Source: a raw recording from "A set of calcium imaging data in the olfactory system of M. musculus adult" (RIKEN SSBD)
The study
In vivo two-photon GCaMP imaging at several levels of the adult mouse olfactory system (sensory neurons, their axon terminals in glomeruli, mitral/tufted cells), comparing activity during nasal airflow and during odors. This is one recording of many.

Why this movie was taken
It belongs to a series in which field anterior3 was recorded at airflow rates 50, 100, 200 and 300 (probably mL/min), some in repeated trials; this is rate 50, trial 4. It shows mitral/tufted cell dendrites in olfactory bulb glomeruli, labelled with GCaMP (variant not recorded; brighter when calcium rises). Both panels show the same 509 x 509 µm field, 1.99 µm per pixel. Left: gray fluorescence, fixed contrast, lightly smoothed. Right: dF/F against the mean of 0-9 s, blurred by 4 µm: black no change, red +30%, yellow +80%, white +150% or more, blue -25%, cyan -50%. 104 frames, 0.429 s apart, 3-frame running mean, 0.0-44.2 s of a 45 s recording. Airflow times are not recorded; onset near 13 s is inferred from other sampled trials of the series and is uncertain here; the end is unknown. No motion or bleaching correction; detector offset not subtracted. Sniffs are not resolved, and fast flicker or banding may be aliasing.

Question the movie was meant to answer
Does calcium in mitral/tufted cell dendrites change during nasal airflow at this rate, and if so when, where and in which direction?

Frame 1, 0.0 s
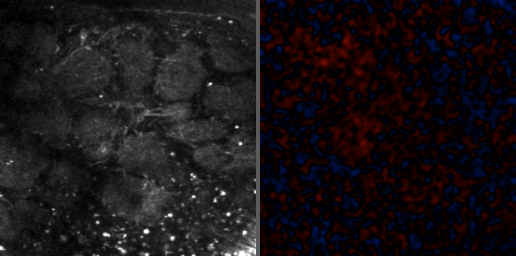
Mitral and tufted cells are resting here, before the inferred airflow onset. Their GCaMP-filled apical dendrites branch into tufts that make up the rounded, faintly textured glomeruli, many roughly 70-100 µm across. Brighter processes running between glomeruli are probably dendrites of these cells, while the dark surrounds likely hold unlabelled periglomerular cells and other tissue. The intense specks clustered beyond one group of glomeruli could be autofluorescent deposits or labelled debris, so I would not read them as activity.

From other work, sensory axons carrying the same odorant receptor converge on a glomerulus and release glutamate onto these tufts. Synaptic currents and spikes spreading back into the dendrites raise calcium, while periglomerular and other interneurons hold the response down. Many olfactory sensory neurons also respond to the pressure of moving air, so airflow without added odor could excite some glomeruli and, through inhibition, quiet others. This trial tests that at the lowest rate of the series.

For now, dF/F is a weak, fine-grained patchwork around zero. A slight excess spans several neighbouring glomeruli and the processes between them, but no single glomerulus stands out. This may be ongoing breathing-related or spontaneous activity, or early bleaching or drift, and it sits within the baseline period.

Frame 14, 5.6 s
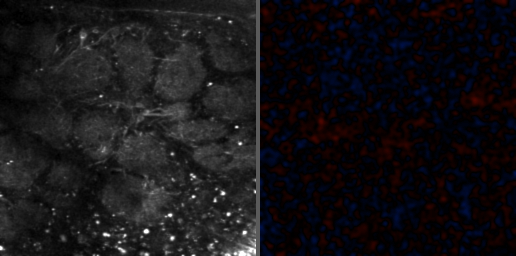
The mitral and tufted cells stay at rest, with no sustained calcium change in any glomerulus. The early excess has gone within about a second, too fast for gradual bleaching or slow drift as I suggested; a brief spontaneous or breathing-linked input, or a start-of-recording effect, fits better.

Since then dF/F has wavered weakly around zero. The central glomeruli and the dendrites between them dip slightly near 4 s, and by 5.6 s a faint rise crosses some of those glomeruli and one farther to the side. These shifts are about the size of the background flicker and do not follow glomerular borders, as shared receptor input to one tuft would. They may be ongoing sniff-driven input sampled too slowly to resolve, or small tissue movement. The tufts keep their shape and resting brightness, so this remains a quiet baseline against which any later airflow response can be judged.

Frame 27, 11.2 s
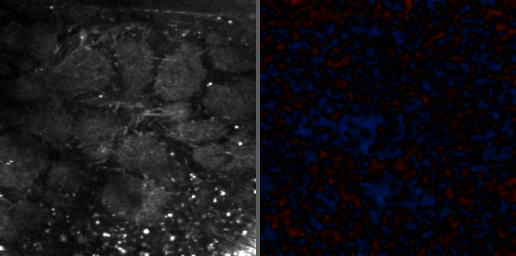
Mitral and tufted cells remain near rest through the late baseline, with weak, reversing fluctuations and no sustained response. Around 7.3 s, GCaMP rises faintly in a glomerulus at the side of the field and in a patch overlapping another at the opposite lower edge. The rise is gone by 8.6 s, and the first glomerulus is slightly below baseline at 9.4 s. Because these patches come closer to glomerular outlines than the earlier ones, some of the wavering may be real input shared by the dendrites of one tuft, probably breathing-linked or spontaneous and sampled too slowly to follow.

From 8.6 s a shallow dip is more widespread, but its strongest patches move between the side glomerulus, the central dendrites and the lower central glomerulus, and it is patchier by 11.2 s. Interneuron inhibition could contribute, but so could small focus shifts or bleaching. This precedes the inferred airflow onset, so I would not call it airflow-evoked suppression.

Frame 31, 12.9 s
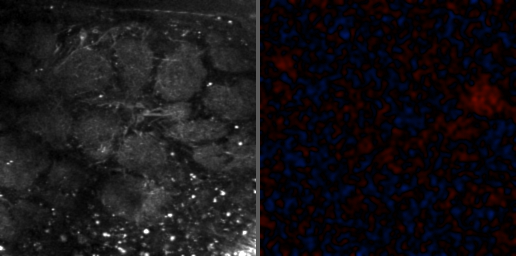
Mitral and tufted cells now show the first calcium rise in this trial that holds over several frames and matches a glomerular outline. At 11.6 s GCaMP brightens only at a small spot on the border between two neighbouring side glomeruli, perhaps a thick dendrite or an external tufted cell. By 12.0 s one of these tufts, and patches of the other, have risen faintly. A third tuft, just above them, is strongest at 12.4 s, at only about +6% averaged over the tuft and +10% in its brightest part, and stays up at 12.9 s while the first two hold or fade. A dim glomerulus on the opposite side brightens in part.

Such selectivity fits receptor-specific input better than focus shift. Probably spontaneous or breathing-linked sensory firing is exciting this one tuft. Early airflow is a weaker explanation: the rise precedes the inferred onset by more than the running mean easily explains, and the other trials sampled from this field show no matching rise there at 12.4 s.

The earlier shallow dip has largely lifted, making bleaching an unlikely cause.

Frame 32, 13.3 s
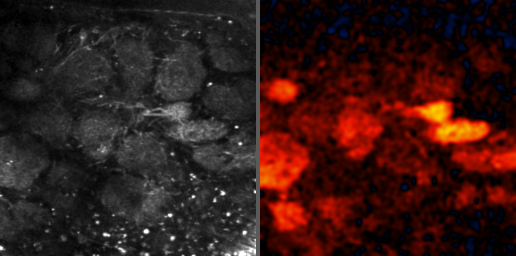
Mitral and tufted cells now respond strongly and together, with GCaMP rising in many tufts within a single 0.43 s step, close to the inferred airflow onset. Other trials of this field at the same rate start rising in the same frame, so the response is locked to the stimulus rather than a chance burst. Two adjoining glomeruli lead at roughly +55-60% averaged over each tuft, and the thick dendrites entering the smaller one rise by about +30%, so calcium is rising in dendritic shafts as well as tufts, perhaps through back-propagating spikes. The large glomerulus at the opposite side, the small dim one above it and another below rise by about +30-35%, the central tuft a little less. The running mean understates these rises.

The large upper glomeruli are up only about +10%, but this need not mean weaker or later input. Across the field the rise strengthens steadily from the upper edge to the lower one, in tufts and haze alike, as expected when a sudden onset catches the line-by-line scan partway through a frame. The leading pair and the small dim glomerulus exceed their neighbours at the same level, so they probably do respond first or hardest.

The side glomerulus that was strongest at 12.4-12.9 s has fallen to near baseline, so its early rise was probably separate breathing-linked or spontaneous input rather than the start of this response.

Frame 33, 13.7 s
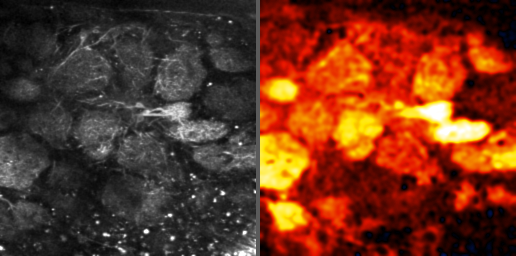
Mitral and tufted cells across most of the field have now joined the response. GCaMP reaches roughly +120-140% in the two leading tufts and about +95% in their entering dendrites, and about +80-95% in the opposite large glomerulus, its small dim neighbour, the one below and the central tuft. Such jumps are what an abrupt rise spread out by the running mean would give.

The large upper glomeruli jump from about +10% to about +30-50%. They gain proportionally more than the leaders, but they are also scanned earlier in each frame, so the onset would be caught later there even if all tufts began together. This movie therefore gives no firm evidence that their sensory input is delayed; a shared, nearly simultaneous drive from airflow is the simpler reading.

The side glomerulus active at 12.4-12.9 s has begun to rise, to only about +13%, and the lower central one is equally weak. Little input or strong interneuron inhibition could explain both. Calcium also rises between the upper tufts, probably in out-of-focus dendrites.

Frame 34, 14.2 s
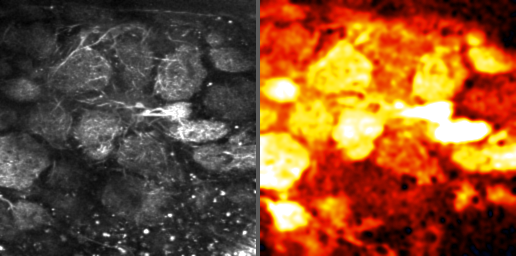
Mitral and tufted cells are still accumulating calcium throughout the field. GCaMP in two of the large upper glomeruli climbs from about +50% to roughly +80-90%, the one between them reaches only about +50%, and their smaller neighbour at the side rises to about +80%. The two leading tufts and their entering dendrites now exceed the +150% display limit, and parts of the small dim opposite glomerulus, the central tuft and the glomerulus low at the side approach or reach it, so I cannot judge their full size. The upper tufts gained about as much in this step as in the last, which fits one abrupt rise spread out by the running mean.

The side glomerulus active before the response reaches about +30%. It lags tufts scanned at about the same moment, so it appears weakly and somewhat slowly driven. The lower central tuft remains low, keeping the response graded, probably by receptor input strength and local inhibition.

One upper tuft has a weaker pocket inside a brighter rim, perhaps where GCaMP-negative axons or interneuron processes occupy the glomerulus, or where dendrites respond less.

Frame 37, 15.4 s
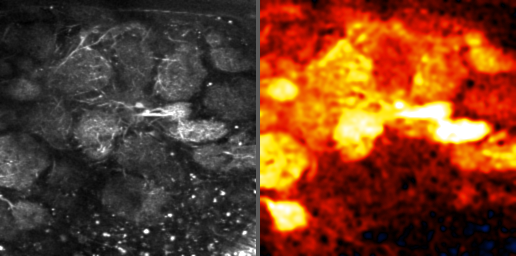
Mitral and tufted cells pass the peak of this response and begin to recover, at different speeds in different glomeruli. GCaMP still edges up at 14.6 s in the large upper tufts (to about +100-120% in two of them) and the central tuft, then falls, leaving those two upper tufts at roughly +50-70% by 15.4 s. The glomerulus just below and beside the central tuft peaks earlier and drops from about +45% to +15%, and a small patch low in the field also fades. The central tuft itself stays above +100%.

Such unequal proportional loss argues against indicator decay alone. Excitatory drive has probably weakened most in these quick-fading tufts, through brief sensory firing, receptor-neuron adaptation or growing periglomerular inhibition. In single trials of this field at rates 200 and 300, calcium instead holds a raised plateau until about 23 s, so air is probably still flowing here and the fade is adaptation rather than stimulus end.

The two leading tufts and their entering dendrites remain largely above the display limit, so their trend is hidden. The weakly driven side glomerulus peaks near +40% at 14.6 s and is already down to about +28%, so it recovers with the rest.

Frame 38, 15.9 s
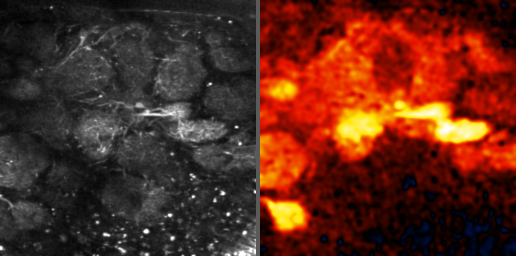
Mitral and tufted cells are now losing dendritic calcium across almost every responding glomerulus, so recovery has become general. The two leading tufts drop back within the display range, to roughly +100-130%, and the thick dendrites entering the smaller one fall with them. The shafts and tufts therefore recover together, as expected if spiking that invades both has slowed.

Recovery still differs between glomeruli. In one step, GCaMP in the large opposite glomerulus falls from about +75% to +40-45%, and two upper tufts fall to about +30-40%, while the central tuft loses only about a quarter, its core staying near +85-95%. The opposite glomerulus rose as abruptly and nearly as far as the central tuft, so a strong onset does not guarantee a lasting response. Input duration and periglomerular inhibition probably set persistence separately from onset, although calcium clearance and indicator decay also shape the fall.

The central tuft's lower lobe stays dimmer than its core, perhaps because fewer active dendrites fill it. The lower central tuft is near baseline, without clear suppression.

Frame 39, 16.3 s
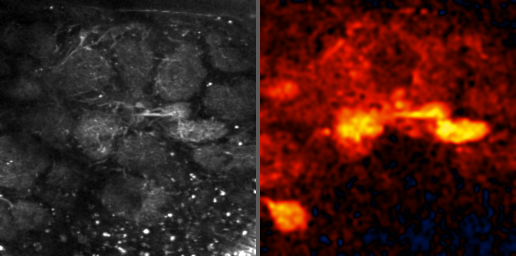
Mitral and tufted cells keep clearing dendritic calcium, and the response is narrowing to a few tufts. In one step GCaMP roughly halves in the large upper tufts and the large opposite glomerulus, both now about +15-20%, and in the small dim glomerulus above the latter, from about +65% to +33%. The central tuft and the larger leading tuft lose only about a third, the smaller leading tuft about two-fifths, and their brightest parts stay near +70-90%; the glomerulus low at the side also persists, near +50%.

Near-halving in 0.43 s suggests that drive to the fast group has nearly stopped, leaving mainly calcium clearance and indicator decay. The slower group may still receive some input, although its larger calcium load could also prolong decay.

As the upper tuft fades, the thick dendrite at its margin stands out, still slightly higher, as does a small spot beside the central tuft, perhaps another dendrite crossing the focal plane. The faint dip among the debris does not outline a glomerulus, so I would not call it inhibition.

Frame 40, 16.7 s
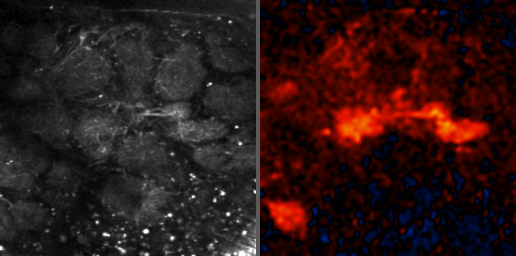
Mitral and tufted cells in the slow-recovering tufts now lose calcium as quickly as the early-fading group did. In this step the brightest parts of the central tuft and the two leading tufts roughly halve, from about +70-90% to +40-50%. The persistent glomerulus low at the side drops from about +60% to +35%, and the dendrites entering the smaller leading tuft dim alongside them.

The extra drive I proposed for this group has therefore probably ended too, leaving mainly calcium clearance and indicator decay. GCaMP near saturation could also have slowed the earlier fall, so persistence need not mean longer input.

The large upper and opposite tufts are down to about +10%. The dendrite at the upper margin and the spot beside the central tuft remain relatively raised, perhaps because densely labelled shafts stand out from the fading neuropil or clear calcium more slowly.

Slight dips now reach the lower central tuft, but they are patchy, so inhibition, bleaching and focus drift all remain possible.

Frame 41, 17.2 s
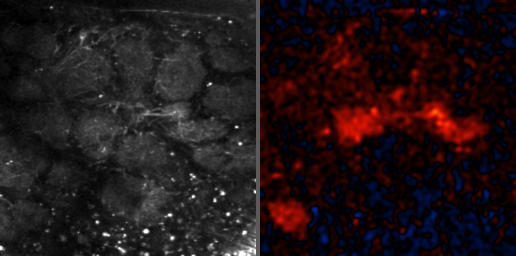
Mitral and tufted cells keep clearing calcium with little sign of renewed drive. The central tuft and the body of the larger leading tuft fall from about +35% to roughly +20% averaged over their active area. This is a little less than the previous step's proportional loss of the leading tuft and close to that of the central tuft, which fits calcium clearance plus indicator decay. The glomerulus low at the side loses a little over a third, to just under +20%, so it now decays at nearly the same pace and need not be receiving extra input.

Within the leading pair, GCaMP stays highest, near +37%, where the thick dendrites enter the smaller tuft and along its junction with the neighbour. The shafts themselves dim to about +12%, so slower clearance from thick dendrites is not a general rule as I suggested at 16.7 s. A few still-active dendrites or an external tufted cell could explain the local persistence.

Shallow dips now spread beyond glomeruli, including near the field's upper edge, where a slight lateral displacement of the tissue, about half a micrometre, can also be detected. Displacement, bleaching or focus drift fits these scattered dips better than selective inhibition.

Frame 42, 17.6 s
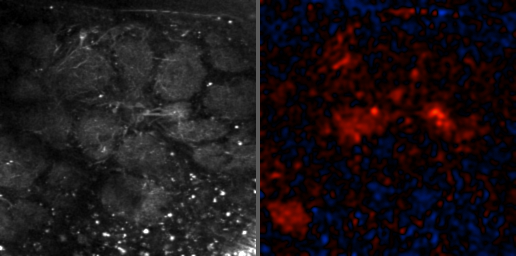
Mitral and tufted cells have cleared most of the calcium from the broad parts of their tufts, leaving a few small, slow-fading sites. The central tuft falls from about +20% to +13%, and the larger leading tuft's body to about +10%. The dendrites entering its smaller partner are nearly back to baseline, so strong spiking along those shafts has probably stopped.

By contrast, GCaMP stays near +30% at the shafts' entry and junction, and the spot beside the central tuft barely changes. A few dendrites or an external tufted cell may still be active there. The glomerulus low at the side falls to about +13%; its step is slightly smaller than the central tuft's, but signals this weak cannot show that its input continues.

The streak at the upper margin holds steady while its tuft fades. Adjacent rises and dips along the bright line at the field's edge suggest small tissue displacement, which could also make this thin dendrite appear active.

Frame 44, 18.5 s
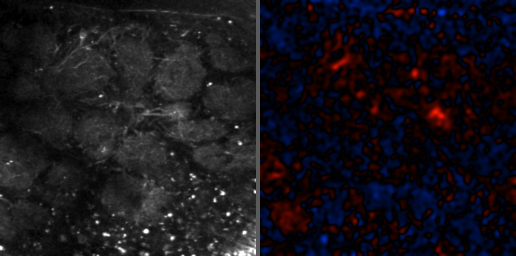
Mitral and tufted cells in the central tuft have returned to baseline, so its broad response is over about 5 s after it began. GCaMP there falls from about +13% to about +6% at 18.0 s, then to near zero. The spot beside it fades over the same second, from about +24% to +11%, which suggests a delayed decay rather than the independent activity I considered at 17.6 s.

The junction of the two leading tufts changes least, near +25%, while the tuft around it is almost flat. This local persistence fits a few still-active dendrites or an external tufted cell. The glomerulus low at the side keeps fading, to about +6%.

The upper-margin streak also persists, but small displacement remains a rival explanation, since edge artefacts persist along the bright line.

The lower central glomerulus now dips more coherently, by about 3-4%. The dip is small, but similar late dips appear there in at least two of three other trials at this rate, so a reduction in tonic input or inhibition following the airflow response is more plausible than chance drift. Dips elsewhere mean bleaching or focus change could still contribute.

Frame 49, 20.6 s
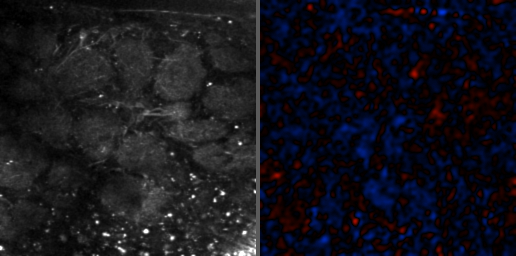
Mitral and tufted cells have now lost most of the remaining local calcium signals. GCaMP at the junction of the two leading tufts sinks slowly from about +25% to +20% by 19.7 s, then halves to roughly +10% by 20.6 s, so the small group of dendrites or external tufted cell I suspected there has probably fallen quiet. The glomerulus low at the side sinks to a few percent.

The upper-margin streak fades almost completely by 19.7 s while the edge artefacts along the bright line barely change. That favours delayed calcium decay in a dendrite over the displacement I raised earlier. A spot at the border of one large upper tuft weakens only slightly, so a slow local signal remains there. This spot and the junction outlast their tufts in the three other trials at this rate too, so they are real, repeatable sites.

From 19.3 s, the central tuft and nearby dendrites slip about 5-6% below baseline, and the lower central dip persists at 3-5%. The same regions dip in the other trials, more consistently than before the response, so the dip probably belongs to the stimulus. Inhibition, or weaker sensory drive after adaptation, could cause it; in odor responses, suppressed mitral and tufted calcium usually goes with reduced glutamate input (PMC8059884). A focus change locked to airflow is not excluded.

A side glomerulus brightens faintly by 20.6 s, still within baseline-sized fluctuation.

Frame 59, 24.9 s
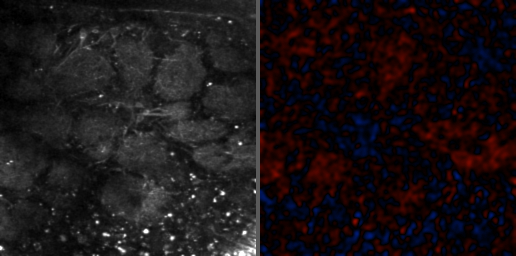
Mitral and tufted cells stay slightly below baseline until about 23.5-24 s, then a weak, distributed calcium rise begins. The faint side-glomerulus signal is gone by 21.5 s and the spot at the upper tuft's border is nearly so. From 21.5 to 22.7 s, GCaMP is down by about 5-7% in the lower central glomerulus and the central tuft, and by about 4% in the tuft below the thick dendrites.

The small dim glomerulus above and beside the lower central one starts rising near 22.7 s, slightly ahead of the rest. By 24.9 s it is joined at about +4-7% by the larger leading tuft, its side neighbour, the large opposite glomerulus and an upper tuft. The lower central dip has reversed, so bleaching cannot be its main cause, and the slight lateral displacement persists, so that cannot be either.

This turn is probably the end of the airflow. In the same field at rates 200 and 300 the sustained response collapses from about 23 s, and the other trials at this rate show the same dip lifting and the same kind of weak rise at about 24 s. Release from inhibition, recovery of adapted sensory neurons or the return of ordinary breathing-driven input could each produce it.

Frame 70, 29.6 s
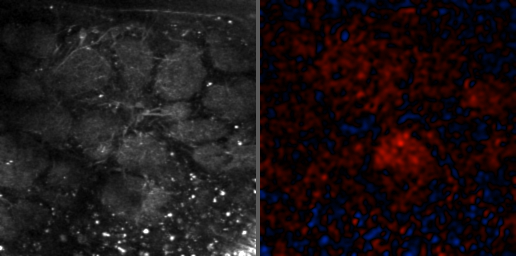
Mitral and tufted cells now show a weak, staggered rise that passes between glomeruli, unlike the nearly synchronous response at 13.3 s. By 25.7 s GCaMP is up about 7-10% in the larger leading tuft, its side neighbour and the small dim glomerulus; it weakens in all three by about 26.6 s. The glomerulus below the thick dendrites, which was among the first to fade after the main response, then rises to about +9% by 27.5 s, while the side neighbour brightens again until 28.3 s. The glomerulus above that neighbour peaks near +8% at 28.3-28.8 s. The tuft below the dendrites fills to about +12%, and +20% in its brightest part, by 29.6 s.

These rises match glomerular outlines and recur in nearly the same tufts, in the same period, in three other trials at this rate, so they are a reproducible after-response rather than spontaneous flicker. Probably the end of airflow lets adapted or inhibited inputs recover, with tufts that responded only weakly or briefly before now among the strongest. Renewed breathing-driven firing could supply the drive, with interneurons limiting spread. Paired rises and dips beside bright spots suggest slight tissue displacement, but that would not readily fill a whole tuft.

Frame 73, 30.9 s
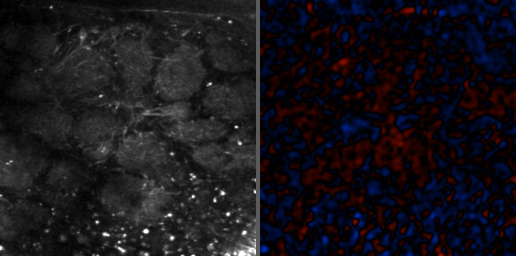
Mitral and tufted cells in the tuft below the thick dendrites now lose most of their calcium, and the weak, staggered rise winds down. GCaMP there falls from about +12% at 29.6 s to about +4% at 30.9 s, leaving a weak remnant, with a small spot near its upper margin, on the side facing the dendrites, fading last. The decline is gradual and takes more than one frame to halve, slower than the fastest recovery after 13.3 s. Drive therefore probably tapers rather than stopping abruptly, although the small signal makes rates uncertain.

The faint rises in the upper tufts and the side glomerulus shrink mostly by 30.5 s. A small site beside the fading tuft brightens briefly at 30.5 s, and a weak rise extends toward the small dim glomerulus, but both are near flicker size. The other trials at this rate also decline over roughly these seconds, as expected if this was a transient following the airflow.

Shallow dips spread along the side and upper corner, crossing glomerular borders, so focus drift or bleaching fits at least as well as inhibition. No second synchronous response has followed.

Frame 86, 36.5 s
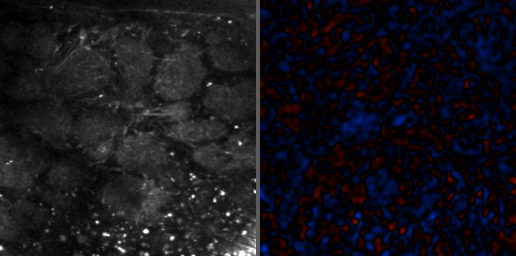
Mitral and tufted cells give one more brief, glomerulus-sized response, then settle to baseline or just below. In the side glomerulus above and beside the larger leading tuft, GCaMP climbs to about +7% at 31.8 s, +11% in its brightest part, and is more than half gone by 32.6 s. A rise confined to one tuft fits a short burst of receptor-specific sensory input, probably spontaneous or breathing-linked. Only a weak rise returns there near 34.8 s.

The tuft below the thick dendrites keeps its remnant of about +4-5% until about 33.5 s, then fades by 35.6 s, so weak input probably continued. A similar slow tail in the other trials at this rate suggests it belongs to the response that follows airflow.

Calcium stays about 3-6% low in the central tuft, joined at about 3% by the lower central glomerulus from 33.5 s and a spot beside the thick dendrites from 34.8 s. These places also dipped around 22 s. Unlike that dip, this one has no clear link to the stimulus: slow focus drift, with some bleaching, is at least as plausible as recurring inhibition or loss of tonic input.

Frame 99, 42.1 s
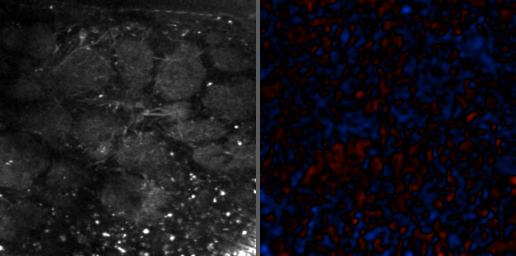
Mitral and tufted cells stay close to rest, with only weak, local calcium changes and no second synchronous response. At 37.3 s GCaMP rises along the central tuft's lower lobe and toward the small dim glomerulus, by about 3% on average and 10% in the brightest part. The rise thins by 38.2 s, leaves a patchy remnant, and returns at a similar weak level by 42.1 s. It spans tissue between glomeruli, where low resting signal exaggerates percentage change, so weak spontaneous or breathing-linked input is possible but not clearly receptor-specific.

The central tuft's upper body stays about 4% low throughout, so one apparent tuft shows opposite changes. Local inhibition or two separate dendritic groups could do this, but a slight tilt or shift of the tissue could too, and a bright speck above the tuft appears raised from 39.5 s.

The lower central dip, about 3%, lifts gradually after about 39 s. As at 24.9 s, this reversal argues against bleaching as its main cause. The dip beside the thick dendrites is weaker and more diffuse by 42.1 s, while the one at the upper side corner persists across glomerular borders, which favours slow focus drift or bleaching there.

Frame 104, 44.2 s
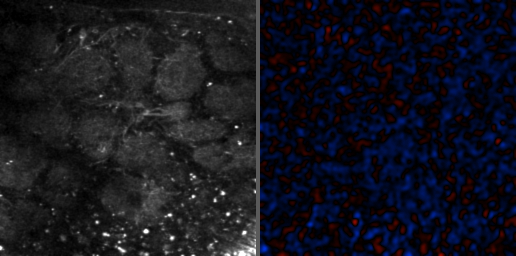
Mitral and tufted cells end the recording with one more brief, single-glomerulus response, then fall to or slightly below baseline. GCaMP in the side glomerulus above and beside the larger leading tuft rises to about +4%, +8% in its brightest part, at 42.9 s, then shrinks to a patch by 43.8 s and is gone by 44.2 s. This appears to be the tuft that fired alone at 31.8 s, so repeated receptor-specific bursts, spontaneous or breathing-linked, are possible, although this one is little above baseline fluctuation. The weak rise around the central tuft's lower lobe breaks up by 43.3 s.

By 44.2 s a shallow dip of roughly 2-4% covers the tuft below the thick dendrites, the lower central glomerulus and some of the surrounding tissue. It spreads within about a second and ignores glomerular borders, so focus movement fits better than bleaching or selective inhibition, although a shared drop in tonic input remains possible.

Overall, calcium rose once strongly and nearly together at the probable airflow onset, faded within about 5 s, dipped slightly in the central and lower central tufts until about 23-24 s, then rose weakly at the probable airflow end. The same sequence in three other trials at this rate ties it to the stimulus, although the valve times are not recorded.

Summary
Olfactory sensory neurons excite mitral and tufted cell tufts within glomeruli, while interneurons restrain them. GCaMP reports the resulting calcium in tufts and dendritic shafts.

Mitral and tufted cells stay near rest until about 12 s, when one side glomerulus rises by about 6% and its neighbours faintly. At 13.3 s, close to the inferred airflow onset, many tufts respond within one frame. Two adjoining tufts, the dendrites entering one of them and a small dim glomerulus on the opposite side are strongest or first. The apparent lag of the upper tufts is largely explained by line-by-line scanning. Most tufts peak near 14.2-14.6 s, two large upper ones at about +100-120%; the leaders, and parts of several others, reach the +150% display limit.

Calcium then clears unequally. The upper and large opposite tufts are near +10% by 16.7 s, while the central tuft, the leading pair and a glomerulus low at the side average about +30-35%. The central tuft reaches baseline by 18.5 s, and a site at the leading pair's junction is down to about +10% by 20.6 s.

From about 19 to 23.5 s the central and lower central tufts sit about 4-7% below baseline. From about 24 to 30 s a weak, staggered rise of about 5-12% passes through several glomeruli. Later changes are smaller.

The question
Yes: calcium in mitral and tufted cell dendrites changes with nasal airflow at this rate. It rises strongly and nearly synchronously at 13.3-14.6 s in most glomeruli, strongest in the leading pair, central and opposite tufts, weaker in a side tuft (about +40%) and weakest in the lower central one (about +20%). Other trials of this field at this rate start in the same frame, so the rise is stimulus-locked.

The response fades within about 5 s. At rates 200 and 300 it persists until about 23 s, so air probably flowed for about 10 s here too and the fade is adaptation during airflow. A weak decrease then appears (19-23.5 s), with a similar map in three other trials; it lifts near the probable end of airflow, so mild suppression or reduced drive is likely, though a focus change locked to airflow is not excluded. The rise after 24 s also recurs. Airflow times are not recorded, sniffing was not resolved, and dips after about 33 s and at 44.2 s may be drift.

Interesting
1. A shared onset is followed by different persistence. The large opposite and central tufts rise together, but the opposite one fades sooner. Input duration, adaptation or periglomerular inhibition may differ between glomeruli. The difference is clear; its cause is not, since GCaMP saturation could contribute. Imaging glutamate release or sensory terminals in the same glomeruli, with and without GABA blockers, would test this.

2. The rise after 24 s is strongest in tufts that responded weakly or briefly at onset, such as the one below the thick dendrites (+45% at 14.2 s, nearly gone by 16.3 s, then +12% at 29.6 s). It may be rebound from inhibition, recovery from adaptation or returning breath-driven input. I am confident that it repeats, not why. Varying airflow duration, with recorded respiration, would separate these.

3. The leading pair's junction stays near +20-25% until about 19.7 s, after the surrounding tuft has flattened, and a spot at an upper tuft's border also lingers. Both recur in the other trials, so these are real local sites. A few dendrites or an external tufted cell may stay active, or clear calcium slowly; I cannot tell which. Sparse labelling with faster, higher-resolution imaging and electrical recording would help.

